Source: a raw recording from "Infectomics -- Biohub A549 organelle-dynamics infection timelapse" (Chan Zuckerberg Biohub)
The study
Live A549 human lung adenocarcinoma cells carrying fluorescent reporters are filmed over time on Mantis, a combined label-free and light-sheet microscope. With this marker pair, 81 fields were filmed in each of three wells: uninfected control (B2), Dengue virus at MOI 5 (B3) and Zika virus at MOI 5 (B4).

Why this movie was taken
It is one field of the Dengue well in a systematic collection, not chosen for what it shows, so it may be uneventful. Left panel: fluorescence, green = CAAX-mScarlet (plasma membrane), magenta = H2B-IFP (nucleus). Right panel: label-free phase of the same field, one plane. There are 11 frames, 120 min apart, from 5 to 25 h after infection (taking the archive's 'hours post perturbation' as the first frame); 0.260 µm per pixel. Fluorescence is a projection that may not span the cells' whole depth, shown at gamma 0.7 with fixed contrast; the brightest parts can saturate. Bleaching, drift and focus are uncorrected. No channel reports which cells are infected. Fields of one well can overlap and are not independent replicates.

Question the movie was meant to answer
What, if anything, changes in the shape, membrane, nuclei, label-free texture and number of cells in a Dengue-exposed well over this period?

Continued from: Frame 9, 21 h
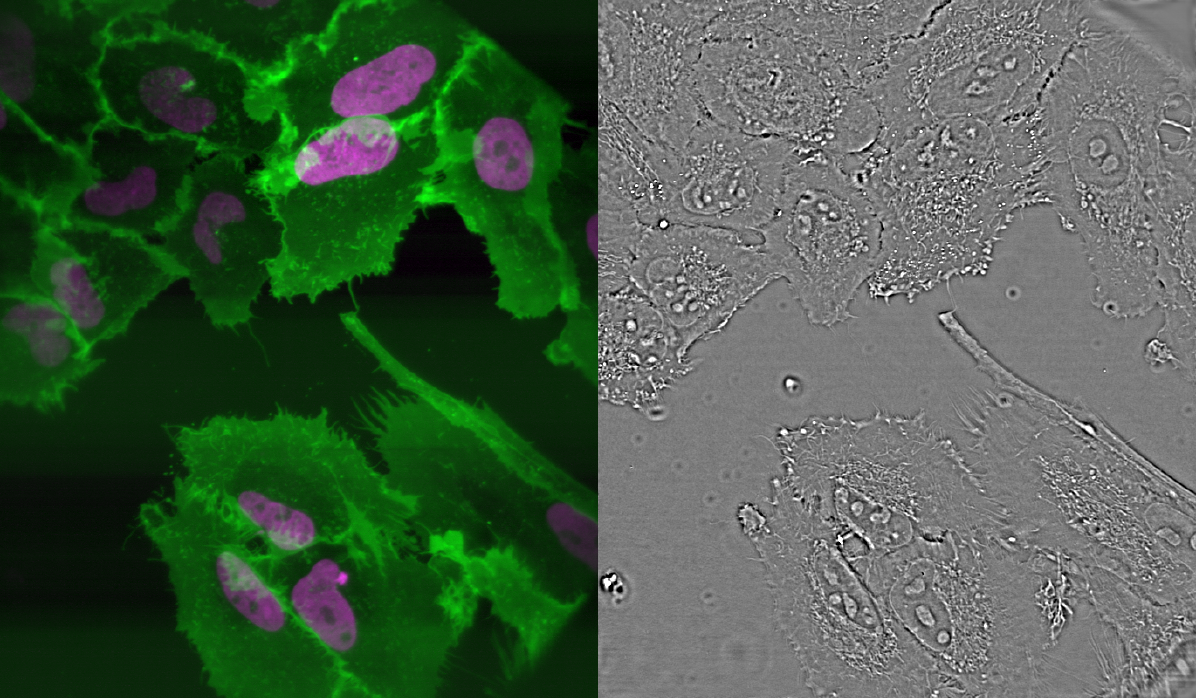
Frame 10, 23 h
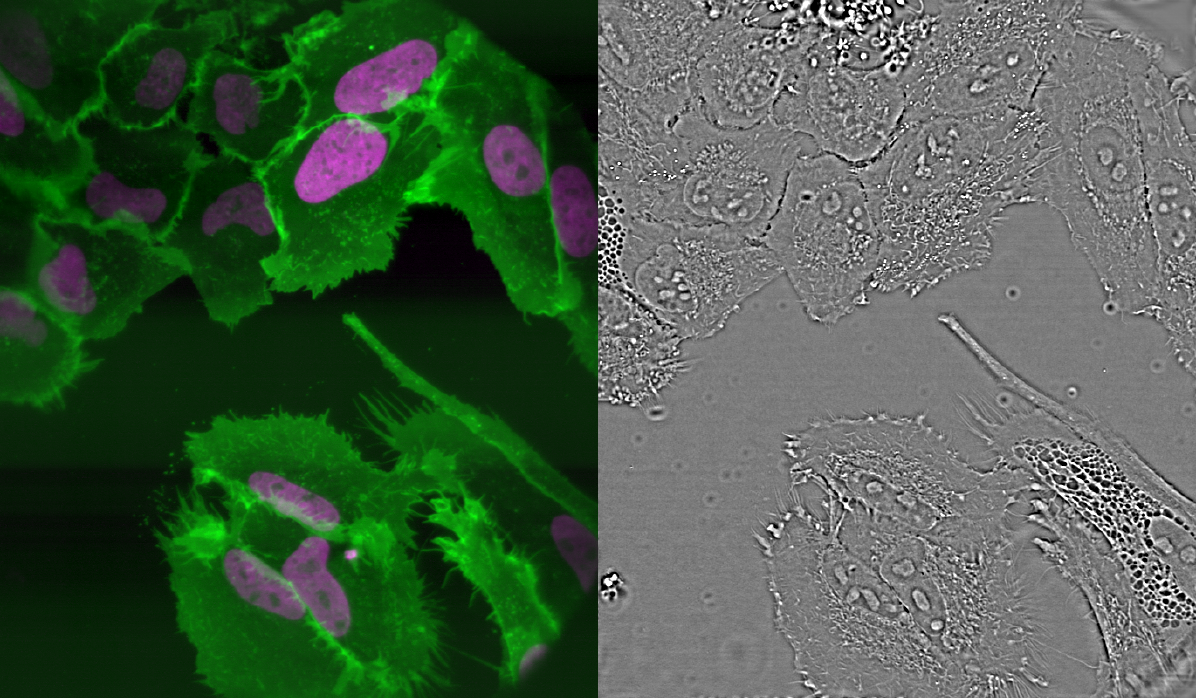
Two or three cells have abruptly developed a foamy cytoplasm, the first change here that could plausibly be a Dengue effect. The broad cell lying along the long process, finely granular at 21 h, is now packed around its nucleus with phase-dark vacuoles mostly 1–2 µm wide; the process beside it, probably the puncta-rich cell's, is not foamy. A left-edge cell shows the same foam, and large refractile bodies crowd the top edge, possibly a dying cell. In other work Zika swells ER into vacuoles (PMC6971992), and Dengue-infected A549 cells show ER-stress signalling by 24 h (PMC2045667), but swollen endosomes or other stress could look alike. No CAAX-rich rims are visible, weakly favouring ER, though the projection may miss them. The foamy cell stays attached with an intact nucleus, so this is not death.

Cycling continues beside it. The upper-left cell with a two-lobed nucleus has probably divided: two smaller cells with compact nuclei and a gap between them now fill its outline, although mitosis itself fell between frames.

Most cells stay granular and spread. The process's last thread has broken, and a gap has opened between the lower-left group and the ruffled cell beside it. The H2B bud now lies apart from its nucleus, favouring a micronucleus or shed chromatin.

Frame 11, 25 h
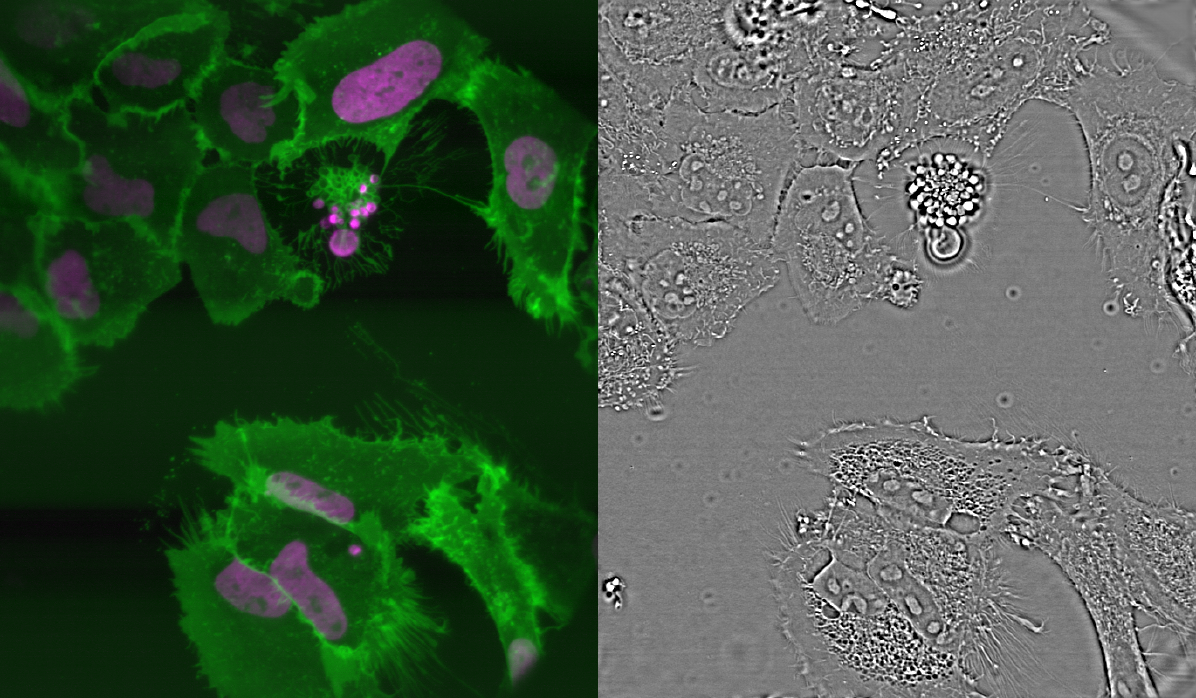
The central cell has died, almost certainly by apoptosis and within two hours. At 23 h it was flat with a smooth interphase nucleus; now it is a shrunken cluster of CAAX-rimmed blebs, its chromatin broken into compact H2B balls and one larger sphere. Retraction fibres mark its former footprint, and one still tethers it to the right-hand neighbour. Scattered chromatin balls argue against mitosis. Dengue can trigger apoptosis in other work, but sporadic death remains possible; this cell showed no foam at 23 h.

Foamy vacuoles now pack the cytoplasm of two lower-left cells that were granular before. Both stay spread, with intact nuclei, while the lobed-nucleus cell touching them remains mostly granular. The cell that foamed first is probably still in view: its nucleus has moved to the field edge, but the cytoplasm beside it is finely granular again. The left-edge foam has vanished too. Foam can therefore apparently clear within two hours, which argues against an irreversible step towards death, and it could reflect infection or passing stress. The long process has also withdrawn, leaving faint membrane tracks. A right-edge cell has become refractile, perhaps rounding. Most others remain spread.

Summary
These A549 cells hold one another through membrane contacts, crawl by extending lamellae, and leave retraction fibres as their edges withdraw. From 5 to 21 h they behaved as an active epithelial population. The central cell pulled away from the lower cluster (7–9 h) but stayed bridged to it until the thread broke by 23 h. It also sealed a contact with a newcomer (15–17 h), and ruffles repeatedly folded and reopened. Cells kept cycling: one mitosis, in a resident upper-left cell, was resolved at 19 h, with two interphase daughters at 21 h, and divisions probably occurred at 11–13, 17–19 and 21–23 h. The state changed late. Foamy vacuoles appeared in two or three cells at 23 h and had apparently cleared from two of them by 25 h, when they filled two spread lower-left cells instead. The central cell broke into blebs and compact chromatin balls between 23 and 25 h, almost certainly by apoptosis. Dengue is a plausible cause of both late changes, but neither marker reports infection.

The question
The movie answers partly. It shows what changed, but cannot attribute the changes to Dengue. Shape and membrane changed throughout through crawling, ruffling and contact turnover, all ordinary for A549. Nuclear changes were mainly mitosis (19–21 h) and apoptotic fragmentation (25 h); general H2B dimming, mostly before 9 h, could be bleaching. Label-free texture changed most distinctively, from granular to foamy in a few cells at 23–25 h. Similar honeycomb foam appeared at the edges of two other Dengue fields at 23–25 h and was not seen in three uninfected fields, which had only isolated vacuoles; the fields are few and those of one well are not independent. Death is less specific, because a blebbing, dying-looking cell also occurs in a control field. Divisions added cells and at least one death removed one, but migration across the field edges prevents a reliable net count. Most cells remained spread at 25 h. Attribution needs replicate wells and an infection readout.

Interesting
1. The two foamy cells at 25 h are probably the daughters of the broad cell that divided at 17–19 h, while the adjoining cell is much less vacuolated. Sisters may inherit a shared viral load or stress state. Confidence is moderate, because the division fell between frames. Test with faster imaging, lineage tracking across wells and later staining for viral NS3 or dsRNA.

2. The foam lacks visible CAAX rims, apparently reversed within two hours in the first cell, and was absent at 23 h from the cell that died. In other work ER-derived vacuoles in Zika-infected cells end in paraptosis-like death (PMC6971992); here vacuolation and apoptosis may be separate outcomes, and foaming may come in pulses. Confidence is moderate for reversal, because that cell lies partly outside the field, and low for mechanism. Test with minute-scale imaging, ER and LAMP1 reporters, a caspase-3/7 sensor and infection staining.

3. A lower-cluster nucleus, lobed from the start and with a small separate H2B body at 11 h, carried a bright bud at 17–21 h that lay apart by 23 h and persisted at 25 h, without an observed division of that cell. It could be a micronucleus or chromatin shed from a bleb; confidence is moderate for separation, low for mechanism. Test with z-stacks, lamin and cGAS markers, and compare frequencies with B2.

